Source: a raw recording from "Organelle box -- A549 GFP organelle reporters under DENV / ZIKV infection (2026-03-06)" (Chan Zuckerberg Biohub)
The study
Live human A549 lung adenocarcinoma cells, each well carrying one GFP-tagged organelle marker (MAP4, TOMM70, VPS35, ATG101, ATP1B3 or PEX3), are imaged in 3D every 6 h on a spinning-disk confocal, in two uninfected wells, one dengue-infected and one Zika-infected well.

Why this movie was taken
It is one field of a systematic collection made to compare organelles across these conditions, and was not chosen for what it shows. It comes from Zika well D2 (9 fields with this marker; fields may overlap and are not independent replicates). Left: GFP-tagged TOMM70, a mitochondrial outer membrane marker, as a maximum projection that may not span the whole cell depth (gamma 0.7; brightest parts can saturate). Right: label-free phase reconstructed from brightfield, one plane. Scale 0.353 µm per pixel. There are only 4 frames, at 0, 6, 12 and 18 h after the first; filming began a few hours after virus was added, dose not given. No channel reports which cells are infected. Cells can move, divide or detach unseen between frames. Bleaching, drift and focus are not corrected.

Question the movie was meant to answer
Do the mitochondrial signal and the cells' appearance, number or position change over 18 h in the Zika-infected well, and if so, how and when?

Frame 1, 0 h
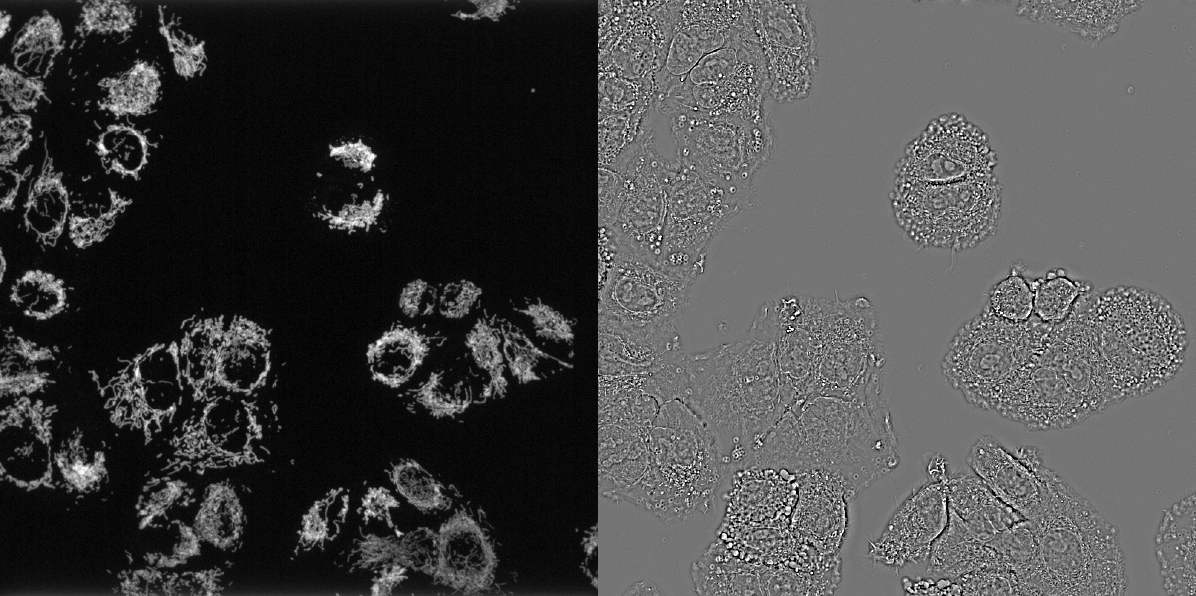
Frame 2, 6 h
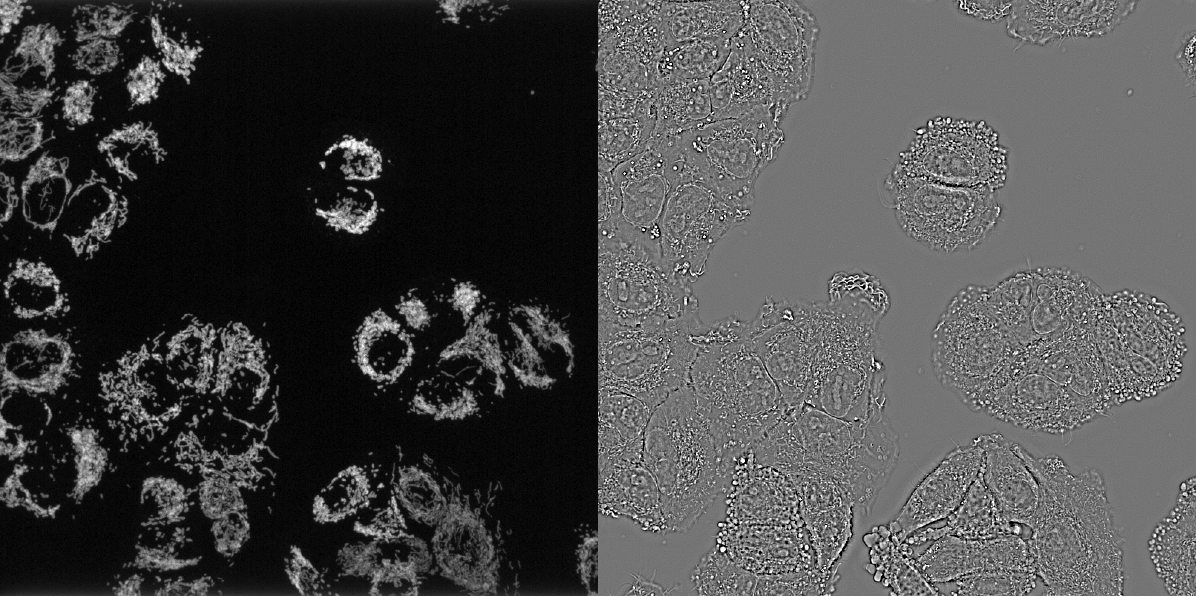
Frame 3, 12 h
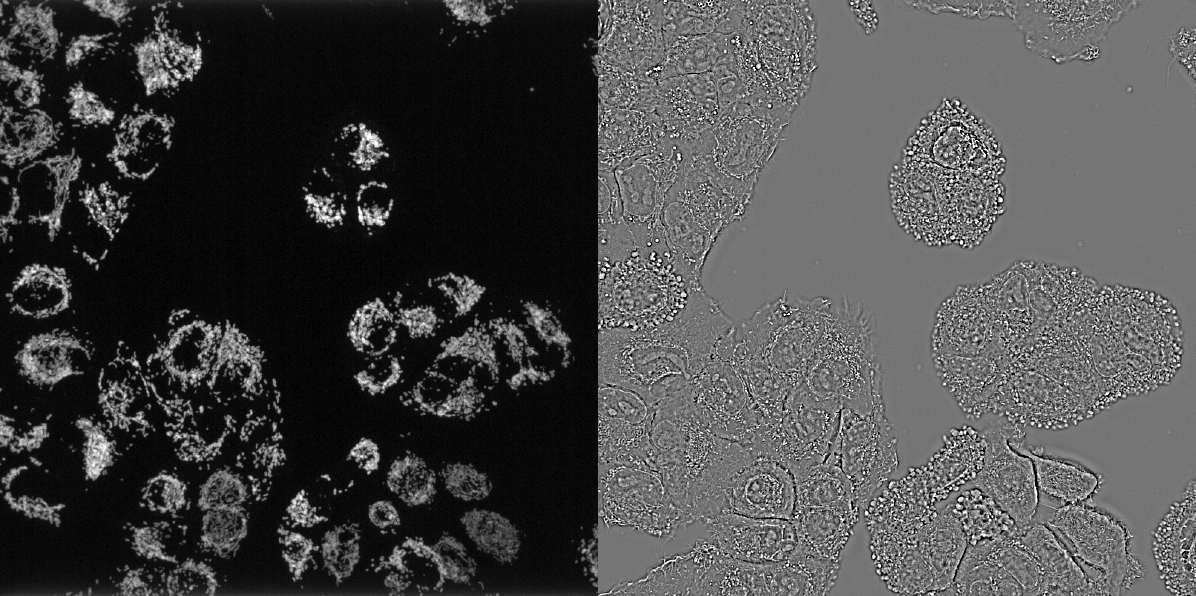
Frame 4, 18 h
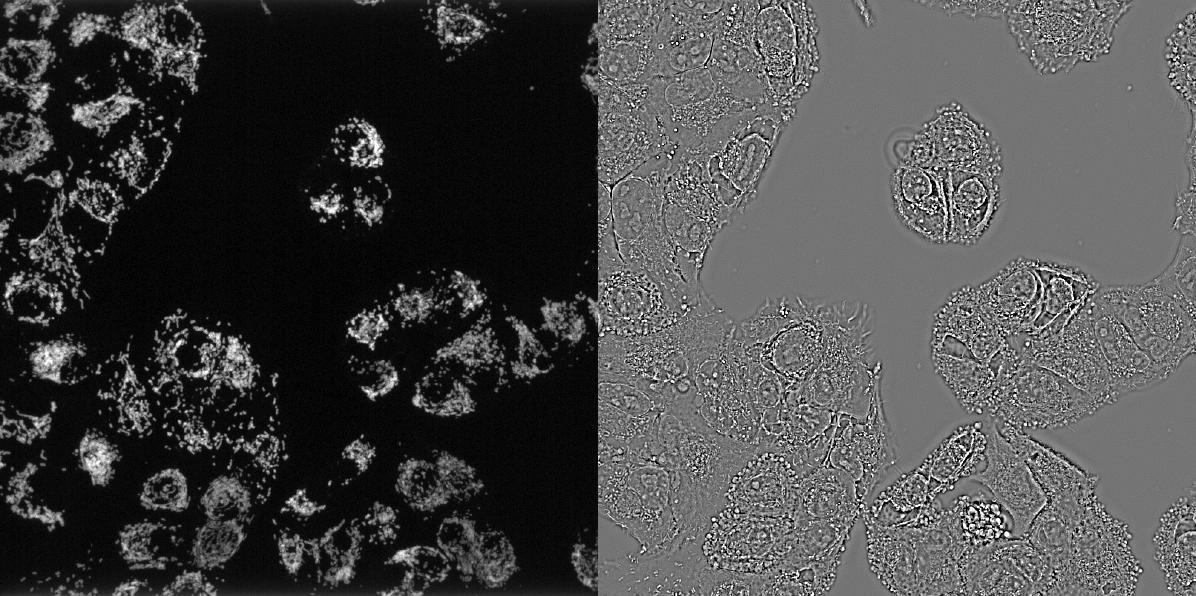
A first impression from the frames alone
Mitochondria fragment progressively and lose length without first collapsing around the nucleus. The cells convert threads and branched tubules into rods, then stubs and dots. Free ends per µm rise at every interval (field 0.38, 0.41, 0.43, 0.51; central group 0.39 to 0.58). In the central group the pieces stay spread through the cytoplasm, so fission/fusion balance changes while outward positioning is largely kept. Many stress responses cause fragmentation and perinuclear clustering together. Two other fields of this Zika well change alike and three uninfected fields change little, as recorded in the summary, but there is one Zika well and no infection marker. Infection, interferon or other paracrine signalling, and a well effect all remain possible.

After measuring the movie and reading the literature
Mitochondria break up across a Zika-exposed well
Over 18 hours in the one Zika-exposed well, thread-like mitochondria in roughly half of the cell-sized clusters became rods and dots while staying spread across the groups examined, and the five comparison and repeat movies showed this far more in Zika fields than in uninfected or dengue fields.

Two parts of the claim go first because they are not established. "Most cells" is too wide: about half of cell-sized mitochondrial clusters are fragmented at 18 h, 11 of 22 or 15 of 28 by two settings, up from 1/26 or 6/25. And "without collapsing around the nucleus" was tested only in the central group. Nuclear centres placed by hand give a median mitochondrial distance of 10.8, 11.8 and 10.5 µm at 0, 6 and 12 h, with no inward shift. At 18 h the nuclei are crowded and their number has changed, so the test could not be run; the group's overall spread is unchanged.

The fragmentation itself is real. Branched threads become rods, stubs and dots in several groups. Free ends per micrometre rise 0.41 to 0.52, line coherence falls, and synthetic cutting moves both measures the same way. The first six-hour step is within error, and several groups do not rise at each interval.

The second Zika field repeats it: 0/24 to 10/28 clusters, or 0/24 to 14/29. Pooled uninfected clusters at 18 h are 6/119 or 21/128; dengue is 5/37 or 12/38. Field-wide end density rose 27 and 33% in Zika, 3-11% uninfected and 2% in dengue.

Evidence against must stand beside this. A sparse-area count did not separate wells, tiles with many ends also rose in dengue and uninfected fields, though less, and one uninfected field rose by 11-14%.

Could processing have made it? A maximum projection can overlay separate pieces or hide a link out of plane, and it may not span the cell. Display scaling and resizing limit fine detail. But all movies share these, and sharpness rose alike where printed. Projection could bias exact lengths; it is unlikely to create a Zika-well trend. Averaging over a field hides unresponsive cells, hence the cluster counts.

What is seen is a shape change in one Zika well. That virus causes it, and that excess fission or reduced fusion is the mechanism, is untested; paracrine signals and an unrelated well effect remain open. Reduced footprint growth in both Zika fields fits a wider effect on these cells but does not choose a cause.

There is no source paper. Zika-induced fragmentation is known in trophoblast cells from 4 hpi (PMC10539660), neural cells (PMC7785723) and retinal pigment cells (PMC7381349); elongation is reported in others. What remains new is the live A549 course. Deciding test: replicate wells stained for viral antigen at the last frame, comparing positive and negative cells, with and without interferon-receptor blockade.

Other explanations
1. Paracrine interferon or another secreted factor, about 20%, included in the 75%. For: the change is spread over several islands. Against: nothing decisive; about half the clusters stay below threshold. Needs an infection marker.
2. Well effect unrelated to virus, about 20%. For: only one Zika well. Against: two uninfected wells and the dengue well do not show a comparable rise.
3. Light damage or reporter level, about 3%. For: bright cells look clumpier. Against: same imaging schedule in controls; brightness and end density hardly correlate in this field (rho -0.09 to -0.16).
4. Focus, contrast, crowding or projection, about 2%. Against: sharpness rose alike and crowding rose more in controls.
5. Fragmentation as part of growth arrest or early death. For: slower footprint growth. Against: rounded pairs consistent with division still occur. Compatible with infection, not separated.

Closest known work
Nearest, opened: PMC10539660. Zika gives rounded, shortened mitochondria in JEG-3 cells from 4 hpi, relieved by DRP1 depletion or Mdivi-1. Same shape change and includes a mechanism; differs in cell type and onset. It also notes elongation in umbilical cord mesenchymal cells.
PMC7785723 (opened): short rods and swollen puncta at 24 h in neural stem and SNB-19 cells, correlating with viral protein, lower MFN2; fixed cells.
PMC7381349 (opened): TOM20, fragmented mitochondria in ARPE-19 and RPE-1 at 48 h. Cites Zika-induced fusion in Huh-7 and dengue blocking mitochondrial fusion in A549; the second makes the weak dengue change here worth noting.
Not opened: PMC13288479 (abstract: Zika replication vesicles cluster by the nucleus in A549); PMC3447926 (abstract: A549 mitochondria are elongated).
What is left as new: a live 6-hourly course in A549, with the pieces staying spread in one group.

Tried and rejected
Measurements against the reading:
- Sparse-area end count did not separate wells: Zika +20%, +20%; uninfected +24%, -4%, +17%. Its mask cuts threads and changes between frames, but it stands as unsupportive.
- Tiles above 0.5 ends/µm also rose elsewhere: dengue 13 to 30%, uninfected 14 to 17, 14 to 23, 14 to 22%; Zika 21 to 49 and 12 to 44%.
- Uninfected B2 field 8 rose 11-14% by itself.
- Length-weighted piece size in the central group is not monotonic (19, 24, 11, 14), and the mitochondrial share of its hull fell 0.213 to 0.188.
- The main field starts with more ends (0.412) than two of three uninfected fields, though similar to the third and dengue.
- Cluster counts depend on smoothing.
- Mean GFP per footprint fell about 11-12% in both Zika fields and dengue, so it is not Zika-specific.
Rejected: island-edge effect (rho about 0) and large-scale clumping (Gini 0.51 to 0.525, within other fields).

